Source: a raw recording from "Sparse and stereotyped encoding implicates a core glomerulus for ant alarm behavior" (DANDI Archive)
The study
The authors image the antennal lobe, the brain's first smell centre, in living clonal raider ants (Ooceraea biroi) to ask how alarm pheromones are represented across its glomeruli, and how alike this is between individuals.

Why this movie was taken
It is one of many odour trials (alarm pheromones, general odorants, paraffin oil control) in several ants, not chosen for what it shows. A transgenic worker, 97-104 days into adulthood, expresses the calcium indicator GCaMP6s in olfactory sensory neurons, whose axons end in the glomeruli; brighter means more calcium. The alarm pheromone 6-methyl-5-hepten-2-one (48%) was given from 2.3 to 7.3 s. Right antennal lobe, two-photon; up is lateral, right is anterior, though the picture may be rotated or mirrored. Left: fluorescence, dim planes brightened. Right: rise over baseline (first two volumes), black 0% or less to white +215%; falls are not shown. Maximum projection of 8 of 33 planes, 15 µm apart, depths 35-140 µm; 0.385 µm per pixel. 40 frames, about 3.6 s apart, 0 to 141.5 s (one volume in 3 of 120), so only one or two frames fall within the stimulus. Sideways movement was cancelled; depth drift and bleaching were not corrected and, with movement, may cause speckle, patches or bright edges at right.

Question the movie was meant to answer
Does calcium in the antennal lobe change around this odour, and if so where, when and for how long?

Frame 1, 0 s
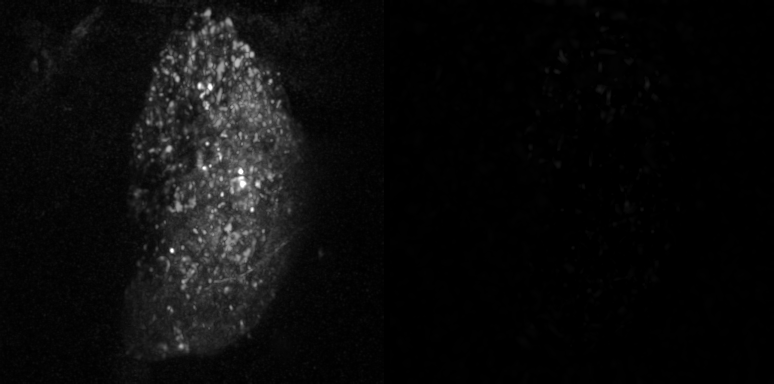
The antennal lobe is at rest, its olfactory sensory axons showing an uneven level of GCaMP6s fluorescence before the odour arrives. These neurons have cell bodies in the antenna and send axons into the lobe. In insects generally, neurons sharing an odorant receptor converge on the same glomerulus, where they synapse onto projection neurons and local interneurons; clonal raider ants have about 500 glomeruli (PMC11265976). When an odorant opens the receptor channels, spikes reach the axon terminals, voltage-gated calcium channels open, and the calcium that triggers transmitter release also brightens GCaMP6s. Because only sensory neurons carry the indicator, this movie reports the lobe's input, not its output.

The experiment asks which glomeruli 6-methyl-5-hepten-2-one recruits, and whether few or many respond.

Now the whole lobe is outlined by resting fluorescence: dense bright puncta fill its lateral and central parts, while the medial end is smoother and dimmer. The puncta are probably swollen axon terminals or indicator-rich clumps, so their brightness alone does not indicate activity, and individual glomeruli cannot be separated in this projection. The rise map is almost empty, with only faint scattered specks; since this volume helps define the baseline, that is expected, and one volume cannot show whether the resting level is steady or includes spontaneous firing.

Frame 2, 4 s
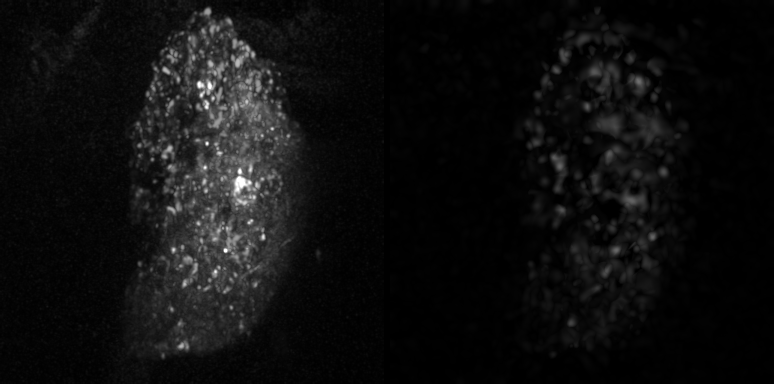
The tissue has probably shifted in depth just as the odour arrived, so this first volume after onset, about 1.3 s in, cannot yet be read as a clean sensory response. Many resting puncta have changed in size, brightness or presence, and the fine fibre near the medial end has partly faded. Olfactory axons do not rearrange in seconds, whereas a small muscle or gut movement can carry different terminals into the imaged planes.

The accompanying rise is weak, patchy and spread over most of the lobe. Its small spots, including those along both margins, are what displaced puncta would produce. Broader, softer patches in the central and anterior lobe could be glomeruli taking in calcium, since GCaMP6s can report spiking within a second, but this ant's paraffin oil trial shows a similar scattered rise at the same moment, so nothing here needs the ketone. All remain well below the map's ceiling. A true odour response should strengthen in fixed places and then fade after the odour ends; displacement could persist or jump about.

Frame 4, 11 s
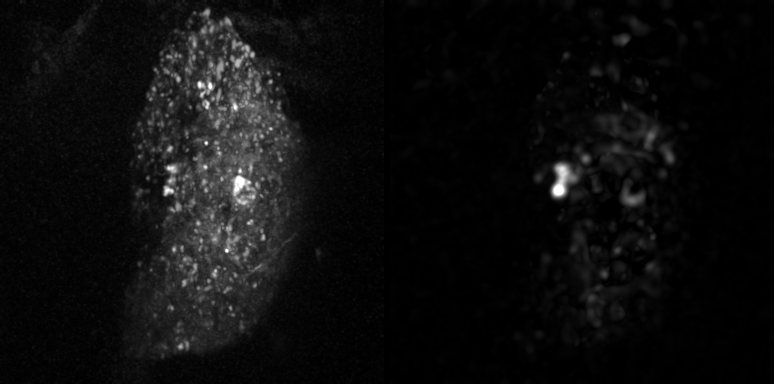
The alarm pheromone is now driving a strong, local calcium rise in sensory terminals near the posterior edge of the lobe, midway between its lateral and medial ends. Two joined spots light up there by about 7 s, as the odour ends, and are brighter at 11 s. The core of the medial one already touches the map's ceiling (about +215%) at 7 s and most of that spot is there by 11 s; the same site brightens in raw fluorescence. Growth in a fixed place while the scattered rise elsewhere fades argues against displacement. The site probably holds one glomerulus or a few neighbours, whose receptors are sensitive to this ketone.

Calcium still climbing about 3.6 s after odour offset suggests continued firing, perhaps because odour lingers around the antenna; slow GCaMP6s decay alone could hold the signal up but not raise it.

The central and anterior patches I favoured as candidates earlier stay weak and are less convincing. A crescent beside the brightest resting cluster persists, but could be a depth-shift edge.

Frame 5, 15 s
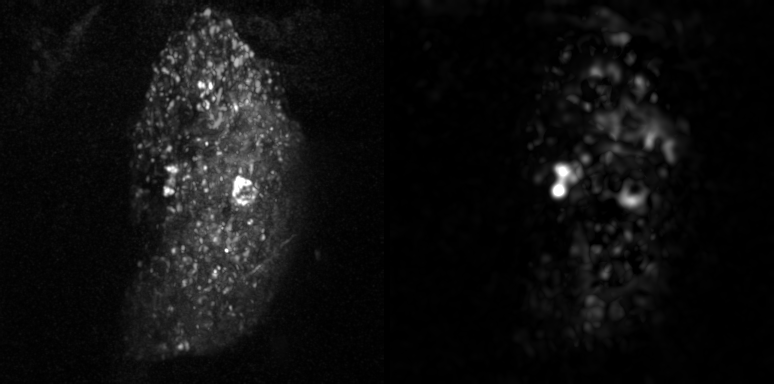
The sensory terminals at the posterior site hold their high calcium about 7.5 s after the odour ended, and the lateral spot has now joined its medial partner at the map's ceiling. The lateral spot is still rising, which needs continuing calcium entry, most likely because ketone lingering at the antenna keeps these neurons firing. The medial spot is clipped, so its peak cannot be timed from the map. The lateral and medial spots stay separate apart from a bridge, and could be adjacent glomeruli or parts of one.

A second, weaker rise is building elsewhere. The crescent beside the brightest resting cluster widens and brightens, with the cluster itself brighter in raw fluorescence, and the anterior and central patches strengthen. Among them, two compact spots near the anterior margin in the lateral half now stand out, at roughly +100% and +60%. Their compact shape makes me less dismissive of them: they may be less sensitive or slower glomeruli. However, small spots appear across the lateral lobe at the same moment, and resting puncta change there too, so renewed depth shift probably contributes.

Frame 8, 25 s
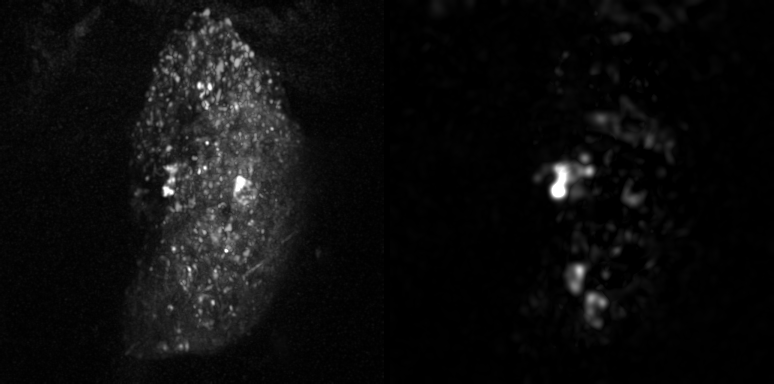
The sensory terminals at the posterior site remain strongly loaded with calcium about 18 s after odour offset, too long for GCaMP6s decay alone and more consistent with continued firing, probably to lingering ketone. Its two spots merge at the map's ceiling from about 18 s, and raw fluorescence, which is less clipped, keeps climbing until about 22-25 s, so net calcium entry outlasts the odour by some 15 s. Weaker neighbours on the anterior side also brighten in place. They may be further glomeruli, spread into adjacent terminals or a slightly different depth.

Two sites stand out in the medial half. One appears abruptly at 18 s, strengthens by 22 s and holds; a second, more medial still, builds slowly from about 11 s and becomes distinct at 25 s. Their fixed, compact shapes suggest glomeruli, either recruited late or firing spontaneously; one trial cannot say which.

The crescent and the anterior and central patches hold until 22 s, then drop together at 25 s, just as the bright resting cluster changes shape. That points to a depth shift, so I trust the crescent less as a response than I did at 15 s. The posterior and first medial sites survive the shift, which favours real calcium there.

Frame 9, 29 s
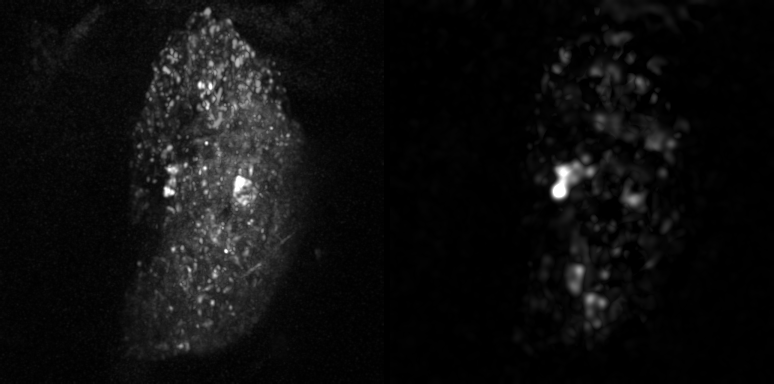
The sensory terminals at the posterior site still hold high calcium about 21 s after odour offset, but the response may be starting to decline at its edges. The medial spot stays at the map's ceiling, hiding any change in its peak, while the lateral spot shrinks to a bright core, the bridge narrows, and the more anterior neighbours dim slightly. Waning receptor drive, as ketone clears or the neurons adapt, would do this. So would a small change in depth, which may also have helped the two spots look fused at 25 s.

Depth shift is clearly a concern here: faint patches return together across the lateral lobe and the crescent brightens again, while resting puncta and the bright cluster change shape in raw fluorescence. Such a synchronous, scattered return is unlikely to be a fresh odour response so late.

The two medial sites persist in place, the second somewhat weaker, so they remain plausible glomeruli.

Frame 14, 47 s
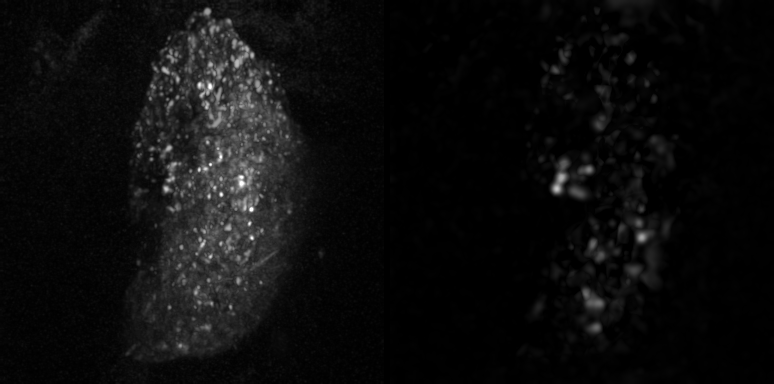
The sensory terminals at the posterior site are slowly losing calcium, some 25-37 s after odour offset. From 29 to 44 s the resting puncta stay largely in place while the lateral spot falls below the map's ceiling and the clipped core of the medial spot shrinks. This supports a real decline, probably as lingering ketone clears and the receptor neurons adapt, so firing wanes and terminals pump calcium out.

The medial sites do not follow this course. The first peaks around 33-36 s and drops by 40 s, just as the second brightens again. Such independent timing suggests spontaneous firing or small depth changes rather than a shared odour drive.

At 47 s the tissue jumps in depth: the bright resting cluster breaks into puncta and new puncta appear across the central lobe. The posterior site's sudden dimming and splitting, and the new spots in the anterior-medial lobe, are therefore not reliable calcium changes. The crescent vanishes with the cluster, further weakening it as a response.

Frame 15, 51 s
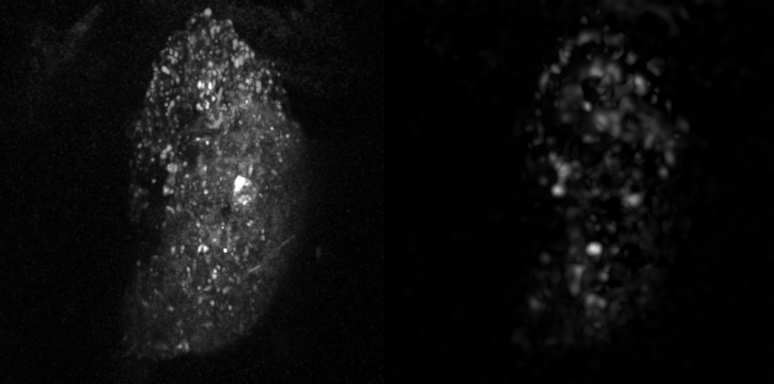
The antennal lobe has moved in depth again, so most of the change since 47 s is different tissue entering the imaged planes rather than new sensory firing. The bright resting cluster, broken into puncta at 47 s, is compact again, many central puncta have gone, and patches of apparent rise appear together across the lateral lobe and along its margins, about 43 s after odour offset. A late odour response is unlikely to arrive so synchronously with displaced puncta. The rise beside the re-formed cluster has the same problem.

The posterior site's medial spot stays in place below the map's ceiling through both shifts, so those sensory terminals probably still hold raised calcium. Its lateral partner is dimmer and the two neighbours on its anterior side have nearly gone; waning firing or lost focus could explain either.

A compact spot in the medial half is now bright, at about +160%. It lies some 13 µm from the first medial site, so these are different terminals. The lobe has returned close to its depth at 44 s, when this spot was weak, so a burst of calcium entry explains it better than displacement, although it lies close to resting puncta. Coming so long after the odour, it is probably spontaneous firing.

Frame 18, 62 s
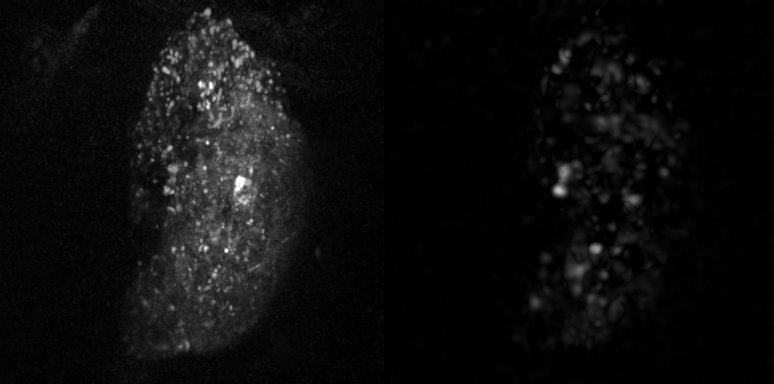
The posterior site's sensory terminals still hold raised calcium about 55 s after odour offset. From 51 to 58 s the medial spot dims and the lateral one nearly fades, yet by 62 s both are brighter and again joined by a bridge. Renewed firing could do this, but resting puncta in the central and medial lobe change at the same step and the fine medial fibre fades, so the site has more likely come back into focus. That makes lost focus a good part of the dimming I saw from 47 s, on top of the real decline before it.

The compact medial spot fades from 51 to 62 s, mostly while resting puncta hold steady, as expected if those terminals are clearing calcium after a bout of firing; slow drift remains possible. The lateral patches also weaken, mostly at 62 s, which fits displacement. A broader medial patch strengthens at that same step, so I do not count it as a new response.

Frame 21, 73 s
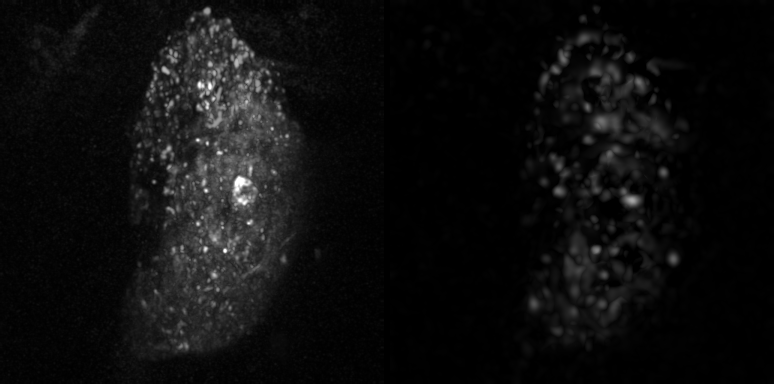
The posterior site's sensory terminals are again losing calcium signal, about 66 s after odour offset. The medial spot dims in place at each step from 62 to 73 s, while the lateral spot and bridge break into faint fragments. Falling receptor firing, with terminals pumping calcium out, would produce this, continuing the decline seen before 47 s. But the tissue is also drifting in depth: central puncta emerge, the fine medial fibre sharpens and the bright resting cluster enlarges. The fragmentation especially looks like lost focus, so I cannot time the decay from this interval.

The rise at the medial edge of that cluster strengthens as the cluster itself expands, so displacement explains it better than new firing. The broad central and anterior patches strengthen gradually during this drift too.

A compact spot appears abruptly at the anterior-medial margin at 73 s, near the fibre. Raw fluorescence there doubles in one step, at a place that stayed dark through every earlier depth shift, so local calcium entry is more likely than displacement, though a resting punctum not sampled before cannot be excluded. It is too late to look odour-driven. The compact medial spot keeps dimming gradually, leaving some residual calcium there.

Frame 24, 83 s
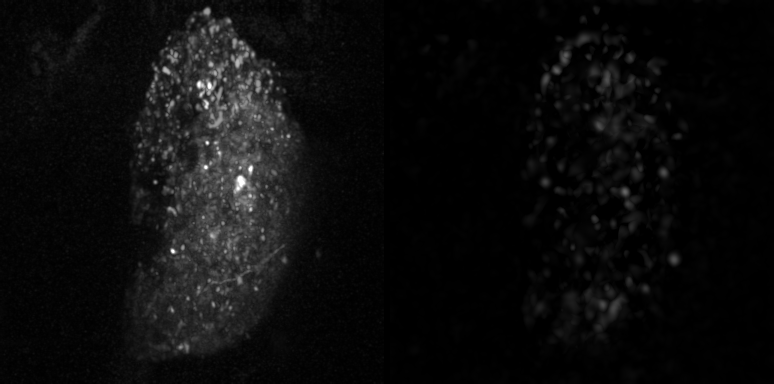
The posterior site's sensory terminals have probably lost most of their odour-evoked calcium, about 73-76 s after odour offset. The best evidence is the match between 73 and 80 s: the resting puncta, bright cluster and broad central patches look much alike, so depth is similar, yet the medial spot is clearly dimmer and the lateral fragments have nearly gone. Waning receptor drive would let terminals pump calcium back down, so decline explains this better than lost focus. A weak spot just posterior to it persists.

At 83 s the tissue jumps in depth again: the cluster shrinks, the medial fibre sharpens and lengthens, and a new bright punctum appears near the posterior edge. The central and medial patches, the rise beside the cluster and the compact medial spot all fall at that step, so their loss cannot be read as calcium clearance. The anterior-medial marginal spot holds through the jump with little change, which supports real calcium in those terminals.

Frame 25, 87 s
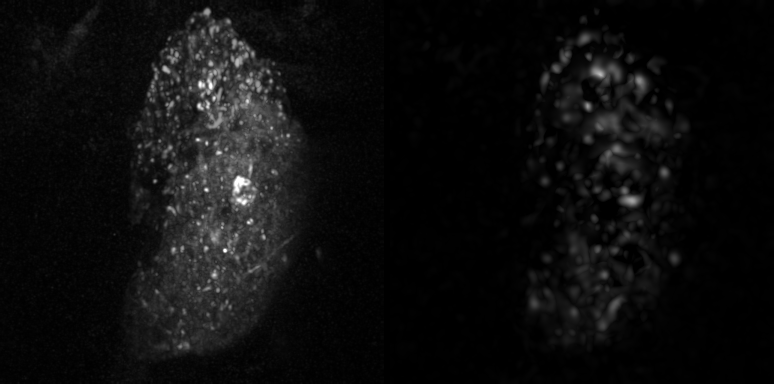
The antennal lobe has slipped back in depth, so most of the apparent rise at 87 s is displaced tissue rather than new sensory firing. The bright resting cluster is large and compact again, the posterior punctum that appeared at 83 s has gone, and the medial fibre is fainter. At the same step, patches return together across the lateral and central lobe and at the cluster's medial edge. A fresh odour response some 80 s after offset would not be expected to follow resting structure so closely.

The posterior site gives the useful result: its strong paired signal does not return with the cluster, and only a weak spot remains near that edge. At 62 s a similar shift restored the pair, so these terminals have probably cleared most of their calcium, although the depth match is imperfect.

The anterior-medial marginal spot dims only slightly at this step, staying on the slow decline it began after 76 s. Fading that ignores both depth jumps is what terminals clearing calcium after a burst would show.

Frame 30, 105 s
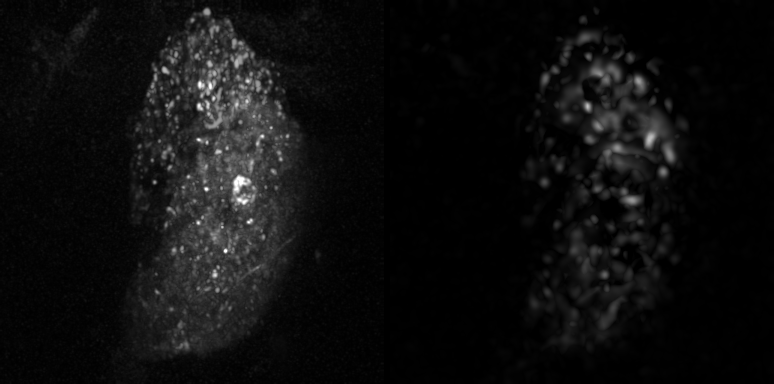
Some sensory terminals probably fire in bouts unrelated to the odour, now about 84-98 s after it ended. The lobe is steadier than before: most resting puncta and the bright cluster keep their places from 87 to 98 s, so local changes are easier to trust. At 91 s an elongated spot in the medial half and a smaller one nearer the medial end peak together and then fade in place, losing half their rise in about 15 s. That is the course of calcium entry followed by clearance, but far slower than the roughly 0.7 s GCaMP6s decay after single spikes in mouse sensory neurons (PMC5898788), so firing or calcium removal must tail off slowly.

A separate pair lights up near the anterior margin in the lateral half at 98 s, strengthens at 102 s and eases slightly by 105 s. It sits where the two anterior spots brightened at 15-22 s, so the same terminals have probably become active again. The pair was dark at 87-94 s with the lobe at a similar depth, which favours firing; puncta that brighten there in raw fluorescence may be these terminals, though other patches strengthen at 102 s and a small depth shift could add to it.

The posterior site stays quiet throughout, with only weak spots there. With the cluster little changed, this supports clearance of its odour-evoked calcium, and the newer spots do not revive that pattern.

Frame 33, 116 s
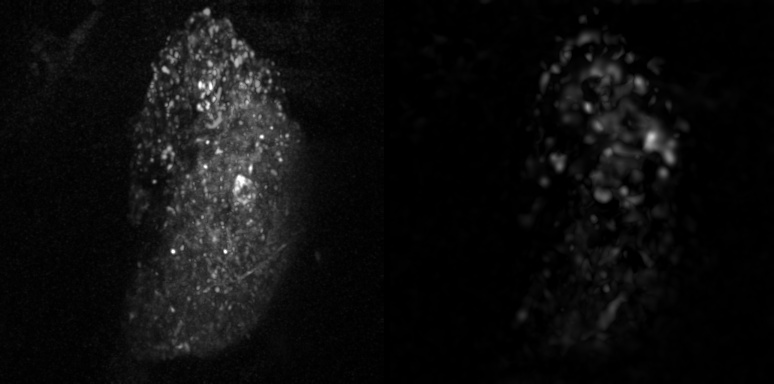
Sensory terminals in the anterior-lateral pair probably keep firing rather than producing one short burst, about 102-109 s after odour offset. The two spots brighten in place from 105 to 109 s, while resting puncta and the bright cluster barely change, and remain strong at 112 s; the outer one then dims. Calcium held this long needs repeated or slowly waning entry, although slow depth drift could still contribute. Because the pair also brightened at 15-22 s and then went dark, this is a second episode, more like spontaneous firing than a delayed answer to the odour.

A small group near the posterior edge also strengthens to 112 s and holds. It is close to the former odour site, but puncta brighten beneath it in raw fluorescence, and a similar patch there appears in this ant's paraffin oil trial, so it need not be odour-driven and is probably mostly displacement.

By 116 s the tissue has shifted in depth: the medial fibre lengthens, a bright punctum appears posteriorly and the cluster shrinks. The broad loss of medial signal and the new rounded spot posterior to the cluster therefore say little about calcium.

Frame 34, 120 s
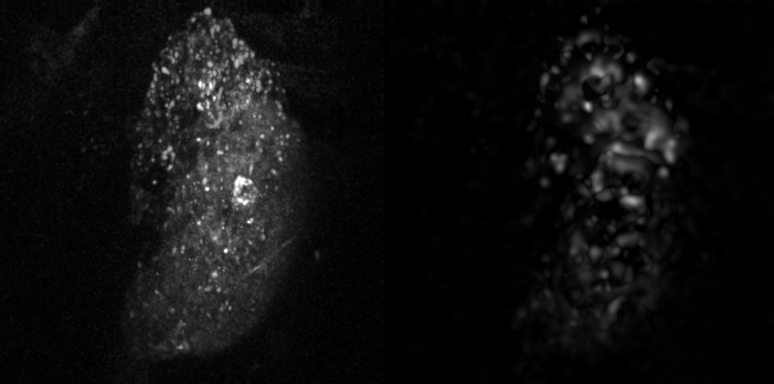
The antennal lobe has slipped in depth again, so the widespread rise at 120 s, about 113 s after odour offset, is mostly displaced tissue rather than new sensory firing. The bright resting cluster opens into a ring of puncta, the posterior punctum seen at 116 s disappears, the medial fibre shortens, and new puncta dot the central and medial lobe. At the same step, elongated bands appear lateral to the cluster, its medial edge brightens, and patches return through the medial half. The rounded spot posterior to the cluster fades, which fits the displacement I suspected.

The inner spot of the anterior-lateral pair dims while the outer one holds. Those terminals may be firing less, but a step that changes so much structure cannot show it.

The small group near the posterior edge barely changes through this shift. Its rise is therefore not very sensitive to this movement, but the resting puncta beneath it are equally stable, so an earlier, lasting displacement remains as plausible as sustained calcium.

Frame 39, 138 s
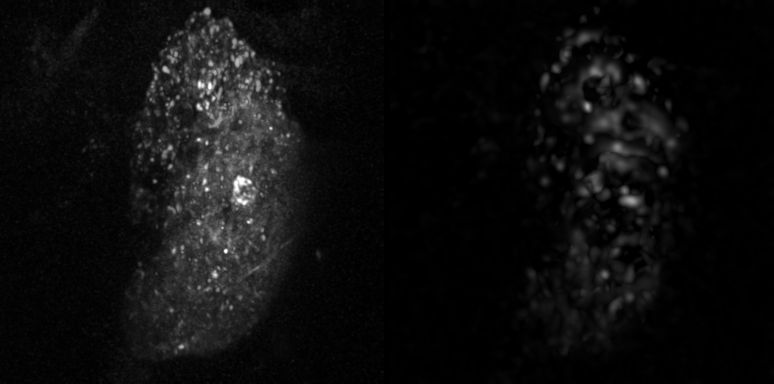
The sensory terminals near the anterior margin appear to be clearing calcium at last, about 113-131 s after the odour ended. Depth is steadier now: the bright resting cluster keeps its ring shape and most puncta stay put. Against that background the anterior-lateral pair fades in place, mostly by 131 s, as expected when firing wanes and terminals pump calcium out. This makes real activity more plausible for the pair, though a second episode so long after the odour is more likely spontaneous than odour-driven.

The small posterior group also dims gradually and breaks into weaker fragments. Because the puncta beneath it weaken too, slow drift remains possible alongside calcium clearance.

A spot farther lateral on the anterior margin flickers, peaks again at 134 s and drops at 138 s. It has risen and fallen with nearly every depth shift so far, and much of the map dims at that last step, so displacement is the better explanation. The rise at the cluster's medial edge persists with the ring, as displacement would.

The strong odour-evoked pattern at the posterior site does not return, leaving that early, slowly decaying response as the trial's clearest candidate.

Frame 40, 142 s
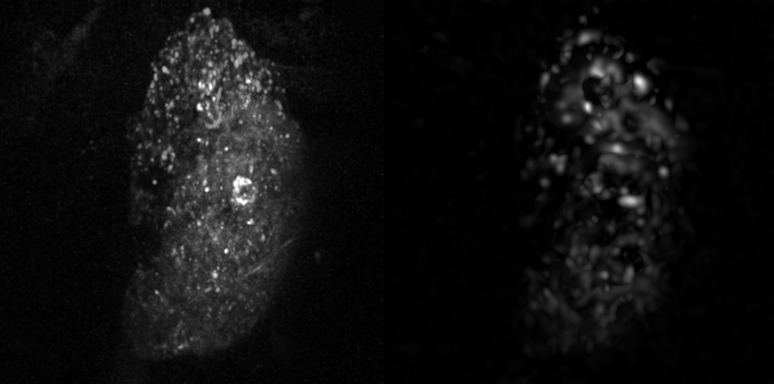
The sensory terminals show no convincing new odour response about 134 s after offset. Several patches brighten together in the lateral and central lobe, including the far-lateral anterior spot and a spot beside the densest lateral puncta. This reverses much of the dimming at 138 s, and although the bright cluster keeps its ring, lateral and posterior puncta change in raw fluorescence. A small depth shift is the simplest cause, and the anterior spot's repeated flicker fits it too.

The small posterior group also strengthens, but puncta beneath it brighten too, so I cannot call this renewed calcium entry. Its fading by 138 s is therefore weaker evidence of clearance than I suggested.

The trial ends with one well-supported response: a local calcium rise at the posterior site, visible by about 7 s, high for tens of seconds and mostly gone by 80 s. Compact spots that lit and faded later, out of step with depth, are probably spontaneous bouts. Drift may hide weaker glomeruli, and comparison with repeats and paraffin oil trials is needed to confirm the link to the odour.

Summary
Olfactory sensory neurons carry odour signals from the antenna to the antennal lobe, where spikes open calcium channels in their axon terminals and trigger transmitter release. GCaMP6s in these axons reports that input, not the lobe's output.

At rest (0 s) the terminals showed uneven fluorescence. As 6-methyl-5-hepten-2-one arrived, the tissue probably shifted in depth, so the weak, scattered rise at 4 s is ambiguous; the same ant's paraffin oil trial shows a similar one. By about 7 s, terminals at one posterior site, midway along the lobe, were gaining calcium in two joined spots. The map clipped there from 7-15 s, but raw fluorescence kept rising to about 22-25 s, declined to 44 s, was still raised at 62 s and mostly gone by 80 s. Lingering odour, continued firing and slow clearance could together explain this course.

Elsewhere, two medial sites became distinct at 18-25 s, and an anterior-lateral pair brightened at 15-22 s and again, more strongly, from 98 s. Compact spots lit abruptly at 51, 73 and 91 s and then faded slowly. Repeated depth shifts, especially at 47, 83, 116 and 120 s, produced much of the remaining scattered rise.

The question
Largely answered for one site. Calcium rose clearly at one compact posterior site, probably one glomerulus or a few neighbours, and stayed up for roughly 70 s. In a second 48% trial of the same ant the same site and its anterior neighbours light up again, from about 11 s, and stay bright to the end at 47 s. In its paraffin oil trial the site does not rise. That trial is an imperfect control, though: the site starts bright in raw fluorescence and fades over 47 s, so it may have been recovering from an earlier odour or firing spontaneously, and a high baseline could hide a small rise. Clipping blurs the peak, sampling every 3.6 s blurs onset, and depth drift prevents timing the decay exactly. Weaker or deeper responses could be missed, since only 8 of 33 planes are shown. Sparse activation agrees with published work on two other alarm pheromones in this species (PMC11265976).

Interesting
1. The posterior site kept gaining calcium for some 15 s after odour offset. Its receptor neurons may keep firing, through lingering ketone or slow receptor shut-off; fly receptor axons also show calcium signals that outlast odours (PMC5960692). I am fairly confident of the persistence, which recurs in the second trial, but not its cause. Measuring odour at the antenna with a photoionisation detector while recording sensilla, and varying dose, would separate these.

2. Single compact spots lit within one or two volumes and lost half their rise in about 15 s, at different places and times (51, 73, 91 s), and the anterior-lateral pair had two episodes. Sensory neurons may fire spontaneously, glomerulus by glomerulus; a compact spot also lights up late in the paraffin oil trial. Confidence is moderate, since these changes do not follow the depth shifts. The more medial of the two medial sites is a different case: it built up slowly after the odour, did so again in the second trial and not with paraffin oil, so it may be a weaker odour response. Long odour-free recordings with a calcium-independent second fluorophore, before and after antennal nerve section, would test this.

3. Very bright resting puncta and a compact cluster accompany the axons. They could be indicator aggregates, swollen terminals or age-related degeneration in this roughly 100-day-old worker. Confidence in any one cause is low. Immunostaining for GCaMP and synaptic markers in young and old ants would help.

